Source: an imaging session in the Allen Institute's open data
# Upper-layer visual cortex is amplified more by surges of arousal than by its level

For 47 minutes the mouse in this session sat almost motionless, with a small pupil, and caught most image changes. Then, within about a minute, she gave up the task and became restless. Her pupil widened by a third and stayed wide, and she began to run in short bouts.

That switch partly separates things that usually travel together: attending to a task, being aroused, and moving. During long rests in the new state, the excitatory cells of her primary visual cortex responded only about a third more to a repeated image. Yet they roughly doubled or tripled that response for a few seconds when she collected water or started to run, and halved it when a run ended. The surges amplified what was on the screen. When the screen was blank, running made most of the cells quieter.

## The circuit and the experiment

Pyramidal cells in layer 2/3 of primary visual cortex (V1) receive the visual signal from layer 4 and the thalamus and pass it to higher areas. Local inhibitory cells keep their firing sparse. Two inhibitory types matter here: somatostatin cells, which inhibit pyramidal dendrites, and VIP cells, which inhibit somatostatin cells. Axons releasing noradrenaline and acetylcholine act on this circuit according to the animal's state.

The Allen Institute imaged 537 excitatory cells, 175 µm deep, in a patch of V1 about 0.4 mm across. The cells carried the calcium indicator GCaMP6s. An "event" below is a sharp rise in a cell's own fluorescence, of about 11% or more. Such imaging misses most single spikes (Huang et al., 2021), so events are probably mostly bursts. "Response" means the number of cells with an event at a flash, and "gain" is how that number changes for the same image. Ranges in brackets, and error bars, are 95% confidence intervals.

The mouse, a 104-day-old female, was head-fixed on a running wheel and watched natural images flashed for 250 ms every 750 ms. She earned water by licking when the image changed. She had met these eight images in only one earlier session. About one flash in 24 was omitted. Five minutes of grey screen came before and after the hour-long task, and ten repeats of a 30-second film closed the session.

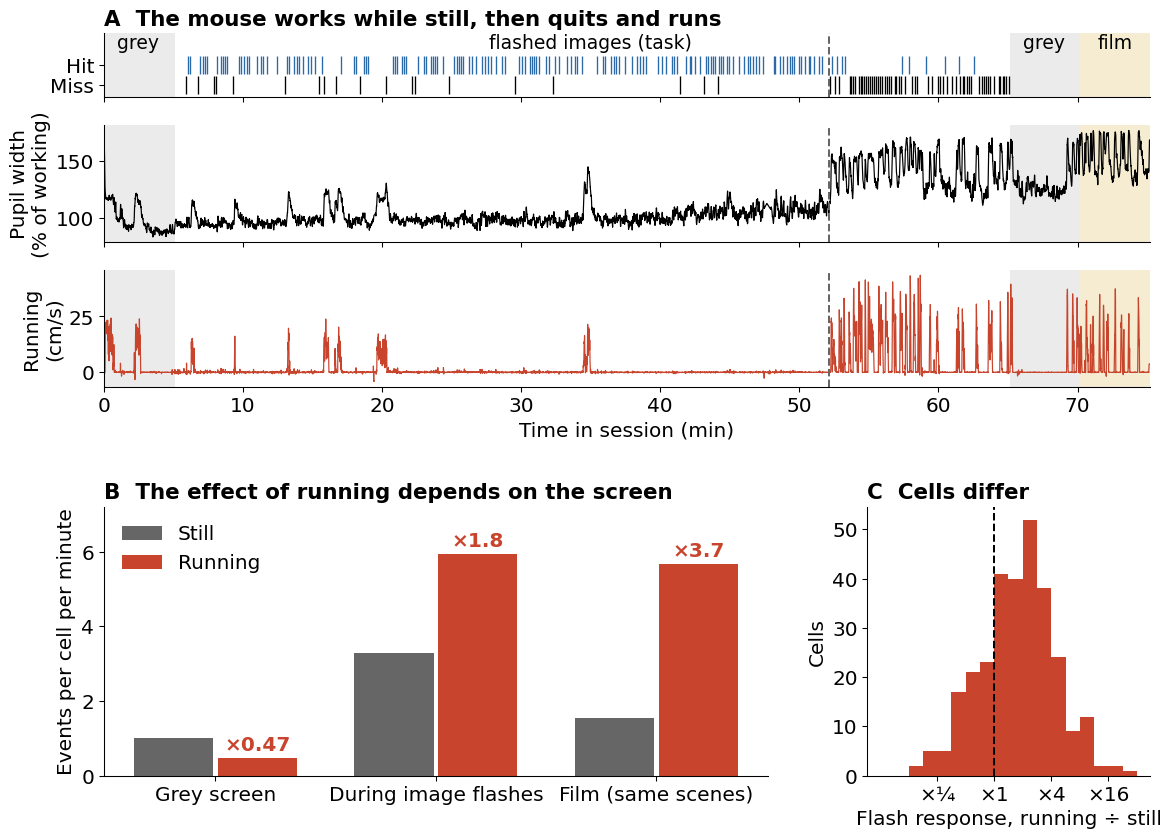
While working she caught 142 of 161 changes (88%), typically licking after 330 ms. She also licked at 5 of 24 sham changes, and cut two-thirds of trials short by licking early. After quitting (dashed line in panel A) she caught 10 of 69 changes. The share of flashes during which she ran rose from 4% to 34%. She had drunk about a millilitre by then, so satiety is the likely cause.

All the measurements below come from this one mouse on this one day. The mechanisms are inferences, because no inhibitory cell or neuromodulator was recorded.

## Running amplifies vision and quiets the background

The effect of running changed sign with the screen (panel B above). A flash recruited 1.8 times as many cells during running as during stillness (1.65–1.97). The film drove 3.7 times as many events (2.8–4.3), comparing the same scenes. On the grey screen, events fell by half, from 1.0 to 0.47 per cell per minute. They also halved when a flash was omitted during a run, although the ordinary half-second gaps between flashes showed no change.

The film shows how much the circuit depends on state. In the short rests between runs it drew only 1.2 events per cell per minute, averaged over all scenes, barely more than grey did. Those few events still followed the scenes from one repeat to the next. The film was being represented, but faintly, until she moved.

Cells did not share the gain equally (panel C). Of 294 image-driven cells with enough events to judge, 48% more than doubled their response during running and 10% more than halved it. A cell's gain in the early runs partly predicted its gain in the late ones (correlation about 0.4).

Eye movements and brain motion explain little of this. The gain was 1.75 for flashes with no rapid eye movement in the preceding second, at least 1.5 at matched gaze positions, and 1.7 when the tissue was steadiest. It also survived deliberately over-subtracting the glow of surrounding axons and dendrites. The quieting on grey is less secure. It rests on 83 seconds of running, mostly in two early runs, and vanishes when events are weighted by size, because a few cells fired intensely.

Other work has found that running raises pyramidal activity during visual stimulation but hardly at all in darkness (Pakan et al., 2016). On a grey screen it activates most somatostatin cells as well as VIP cells (Dipoppa et al., 2018). A plausible reading is that running strengthens both inhibition and the visual drive. Weak spontaneous input then fails to reach threshold, while input from an image gets through more strongly.

## The gain follows rising arousal

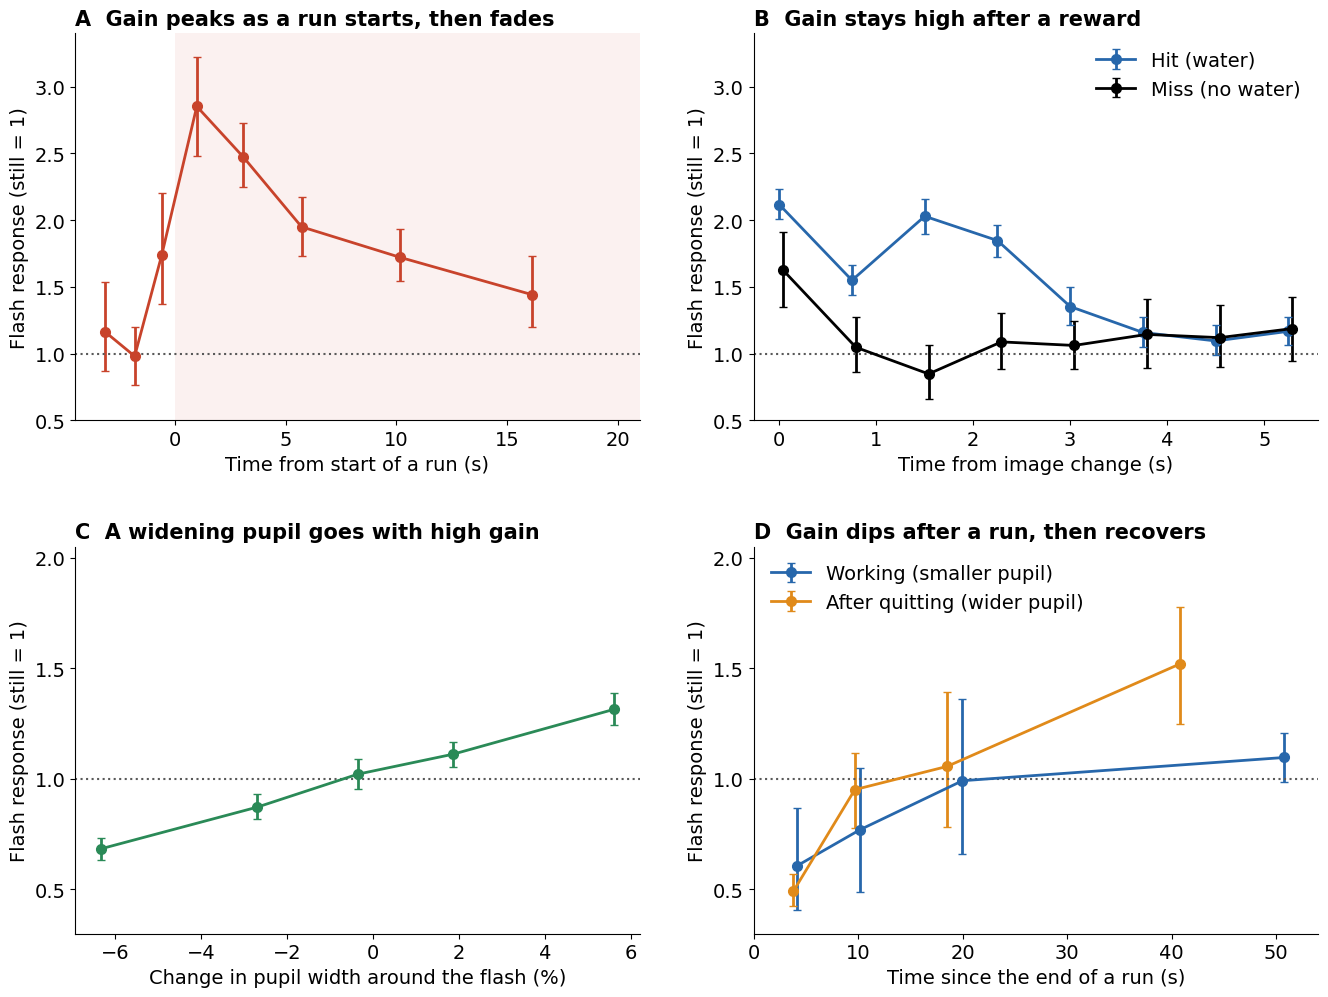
The gain did not simply track the legs (panel A). In the last second or so before a run got under way, responses were already 1.7 times their resting size (1.4–2.2). They reached nearly three times in the first two seconds of a run, then sank to 1.4 times once the run had lasted more than 12 seconds. The decline was nearly the same at matched speed, and the pupil stayed wide throughout. Speed itself mattered little: the gain was 1.65 at a slow walk and 1.9 above 30 cm/s.

A similar modulation operated while the mouse sat still (panel C). In the fifth of flashes when the pupil was widening fastest, 1.9 times as many cells responded as in the fifth when it was narrowing fastest (1.8–2.1). The ratio was still 1.7 with no licks or rapid eye movements nearby, though small fidgets were not measured. The active cells identified the image on 97% of flashes during widening and 86% during narrowing. The widening came in the second after the strong response; widening just before a flash predicted no gain.

Stronger responses during dilation are known (Reimer et al., 2014), and the time course suggests a source. In cortex, noradrenaline axons lead the pupil by about a second, become active before walking starts, and fade as it continues. Acetylcholine axons stay active throughout the walk (Reimer et al., 2016). The gain here resembles the noradrenaline signal, with a small sustained remainder that could be cholinergic. That assignment is a guess based on timing alone.

## A dip after each run hides a modest lasting gain

For six seconds after a run ended, flashes recruited only half as many cells as during long rests (0.44–0.59), although the pupil was still wide (panel D above). The dip followed 27 of the 28 runs that could be judged, both before and after the mouse quit, and faded over 10 to 20 seconds. Even cells with no lingering calcium signal showed it. Inhibition that outlasts the run, or a lull in noradrenaline, could produce it.

Because the restless mouse ran so often, more than half of her still time fell within 15 seconds of a run. Averaged over all of it, repeated images drew 1.05 times their earlier response (0.87–1.22), as if nothing had changed. Beyond those 15 seconds they drew 1.3 times (1.1–1.5), or 1.2 at matched gaze. That estimate comes from only nine rests, and sustained arousal is just one possible cause.

Pupil width itself was a poor guide to gain. Across still flashes, the widest fifth gave 0.93 times the response of the narrowest (0.80–1.06), and leaving out the dips made little difference. Her early runs took place with a slightly smaller pupil than her long late rests, yet recruited 1.6 times as many cells.

The lasting state may also have altered which cells fired. The pattern of image preferences correlated at 0.60 across the switch, against about 0.75 between earlier periods. A small shift in gaze or slow drift of the tissue could also account for that.

## A reward is followed by three seconds of stronger vision

After a missed change, the response fell back to its usual level by the very next flash. After a hit it dipped and then climbed again, although the image was only repeating and the mouse was not running (panel B above). Flashes 1.5 and 2.25 seconds after a hit recruited twice as many cells as those after a miss (1.6–2.6). Counting only misses made while she was still working, the ratio was 1.6 (1.3–2.2). The difference had gone by 3.75 seconds. Over the same period the pupil widened by 5% after hits and by less than 1% after misses.

This looks like amplified vision more than a response to water. Cells tuned to the image on the screen shared fully in the increase. On the 14 occasions when a flash was omitted in this window, the cells were no more active than at other omissions.

Licking could contribute. An unrewarded lick was followed by one enhanced flash (1.5 times) and then by two depressed ones (0.8 and 0.7 times). Reward always brought a longer bout of licking, so drinking and reward cannot be separated here. A cell's gain after reward only weakly predicted its gain during running (correlation 0.2 to 0.3), but both measures are noisy.

Reward activates VIP cells across the cortex, with slow responses especially common in V1 (Szadai et al., 2022). Release from inhibition through those cells would fit the delay. One consequence is that the rewarded image is represented strongly for several more flashes, which might help the circuit learn images that are still new to it.

## Cells fire in a repeatable order

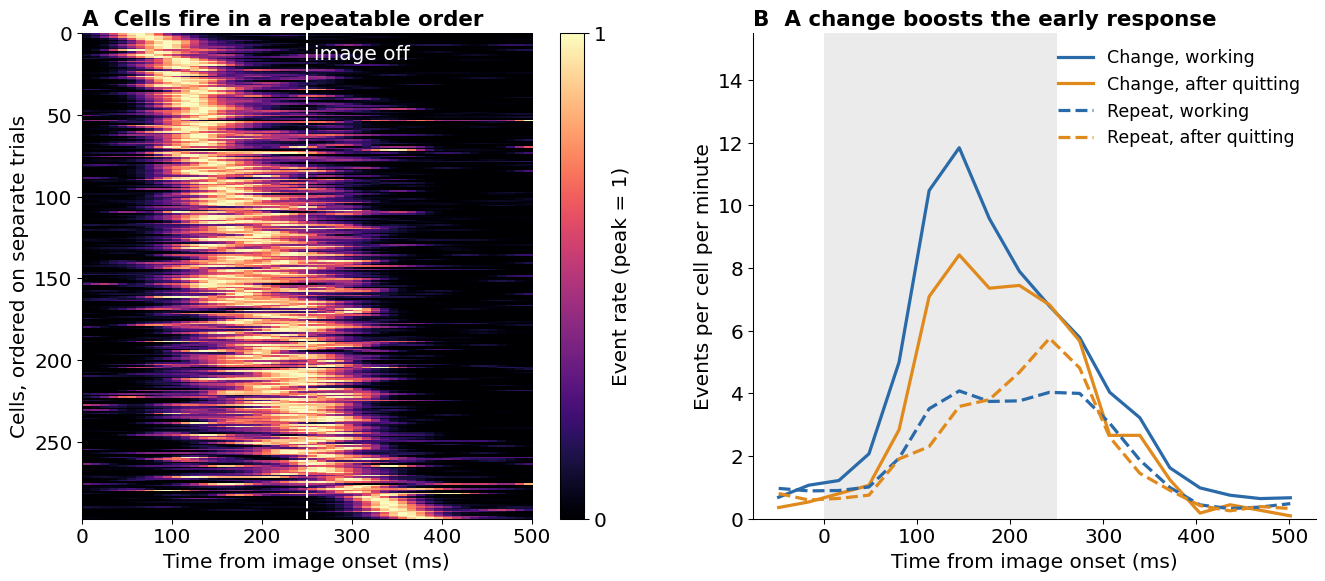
A flash set off activity that unfolded for longer than the image lasted (panel A). Among 297 well-sampled cells, the typical cell's events came 197 ms after image onset, and the central 80% of cells spanned 125 to 265 ms. Nineteen cells fired later than 300 ms and were probably responding to the image's disappearance. These times mark the middle of the calcium rise, not the first spike.

The order held across separate sets of trials (correlation 0.89). It was unrelated to a cell's position or the size of its events, so it is neither a wave crossing the patch nor a by-product of signal strength. Cells driven by two images kept their timing only partly from one to the other (correlation 0.51). Single events also scattered, with the middle half of a cell's events covering about 80 ms. This is a loose order, not a precise chain.

Timing therefore depends on both the cell and the image, but little on the strength of drive. A cell fired only about 6 ms earlier for its best image than for its second best, and roughly 10 ms earlier at an image change or during running. My guess is that early cells receive direct input, while later ones rely on slower routes or wait for inhibition to relax.

## The change signal outlasts the mouse's interest

While the mouse was working, a changed image recruited about 20 cells, against 9 for the same image repeated. The extra activity came mostly early (panel B above). Over the whole task, events in the first 200 ms rose 2.6-fold and later events 1.6-fold. Repetition thus removes mainly the opening part of the response, which comes well before the lick.

After she quit, a change still drew 1.7 times the response to a repeat (1.3–2.1), down from 2.1. The active cells identified the new image on 95% of the changes she then ignored, against 97% of hits. The change response during stillness was 20% smaller than before (3–34%), but away from the dips after runs the loss was about 12% and within chance. Her hit rate fell by far more, from 88% to 14%. A weakened change signal was still in V1, and the failure to act most likely lay downstream.

Short-term synaptic depression can produce such a signal: inputs used by the repeated image weaken, while those for a new image are fresh (Hu et al., 2021). That model also predicts that a pause lets the synapses recover and mimics a change. Here the flash after an omission drew a 1.3-fold response, and the working mouse licked at 53% of such flashes, against 12% of ordinary repeats. She was fooled often for such a modest increase, so the size of the response in this patch is unlikely to be her only cue.

## Sixteen cells prefer the blank screen

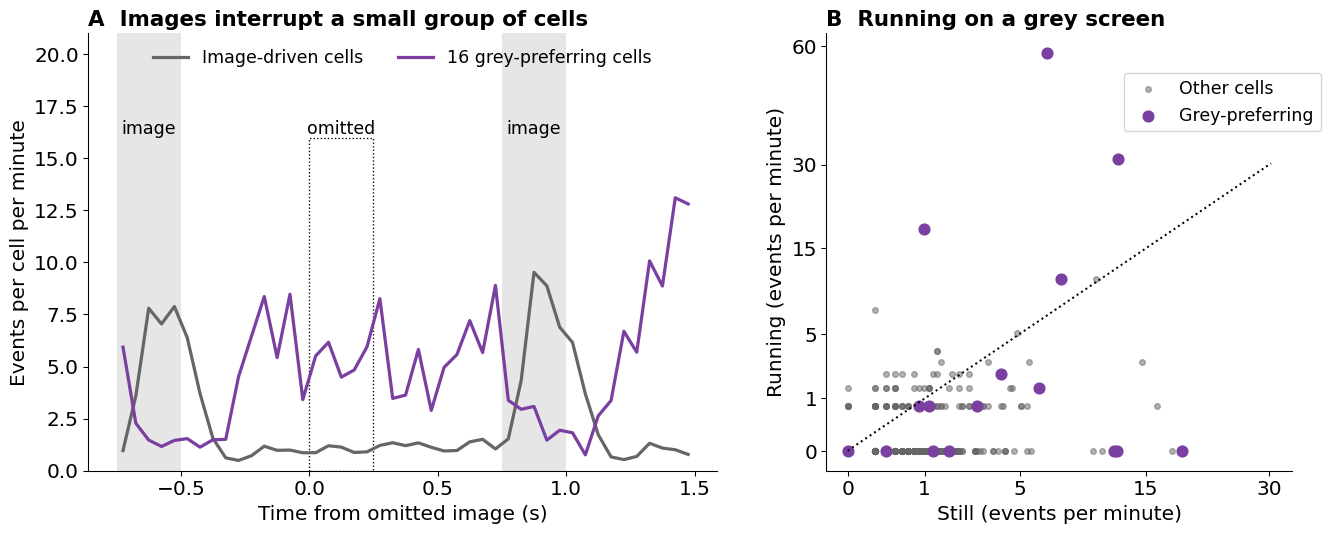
About sixteen cells (3%), ten of them unmistakably, behaved in the opposite way to the rest. They produced 6.4 events per minute in the grey gaps and 1.5 during flashes. When a flash was omitted the group carried on, at 5.3 per minute (panel A), although a few members fell silent and may instead respond late to an image's disappearance. In the still mouse, the film cut the group's rate to less than a tenth of its value on grey. What might pass for a signal of the missing image is better explained as firing that no image arrived to interrupt. No single cell fired significantly more during an omission than in the gap just before it.

Four of these cells were driven by running on the grey screen, three of them strongly, and their average rate rose about fourfold (panel B). They showed this in both grey periods, an hour apart. The other twelve mostly slowed or stayed silent, and the remaining 521 cells fell from 0.87 to 0.25 events per minute. During running on grey, the four cells produced 47% of all events in the field. During running with the film on, the same four produced only one event per minute.

These few cells thus signal movement in the absence of visual contrast. VIP cells are also driven by running and can be suppressed by familiar images (Pakan et al., 2016; Garrett et al., 2020). The sixteen carry an excitatory genetic label, so my guess is that they are pyramidal cells which receive the inhibition evoked by images but little of the excitation. A few mislabelled interneurons cannot be ruled out.

## Ten cells per flash, and a reserve that these images miss

All of this modulation acts on a very sparse code. The median cell produced 1.2 events per minute during the task. A typical flash recruited 10 of the 537 cells, and none recruited more than 56. The busiest tenth of cells produced 39% of events. Event sizes were skewed too: the median was a 17% rise in fluorescence, while one in a hundred exceeded 100%.

Over the hour, 385 cells (72%) responded to at least one image, a third to a half of them to only one. Yet the typical responsive cell answered just 7% of flashes of its best image, and only 12 cells answered more than half. Neighbouring cells shared a favourite image no more often than distant ones (13% of pairs in both cases).

Even so, a single flash's active cells identified the image 94% of the time on held-out trials, where chance is 12.5%. The 44 most reliable cells achieved 87% alone, and the other 493 achieved 81% without them. A small dependable core and a large occasional cast each carry most of the message.

Ninety-nine cells (18%) showed no detectable relation to the flashes, even pooling over images. Many were waiting for something else. Thirty-nine of them followed the film, and the group's rate rose from 0.4 events per minute in the still mouse during the task to 3.1 when she ran during the film. Sixty cells (11%) followed nothing that was shown, and typically produced 15 events in 75 minutes. They were dimmer and smaller in outline than responsive cells, so some of their silence may reflect poor visibility.

Missed single spikes exaggerate this sparseness. Beyond that, my guess is that most cells sit just below the threshold for a burst, even when an image suits them. A modest shift in excitability would then double or halve the number that cross it. That would explain why the start of a run, a drop of water and a widening pupil all come with large gains, and why they add little activity when there is nothing to see.

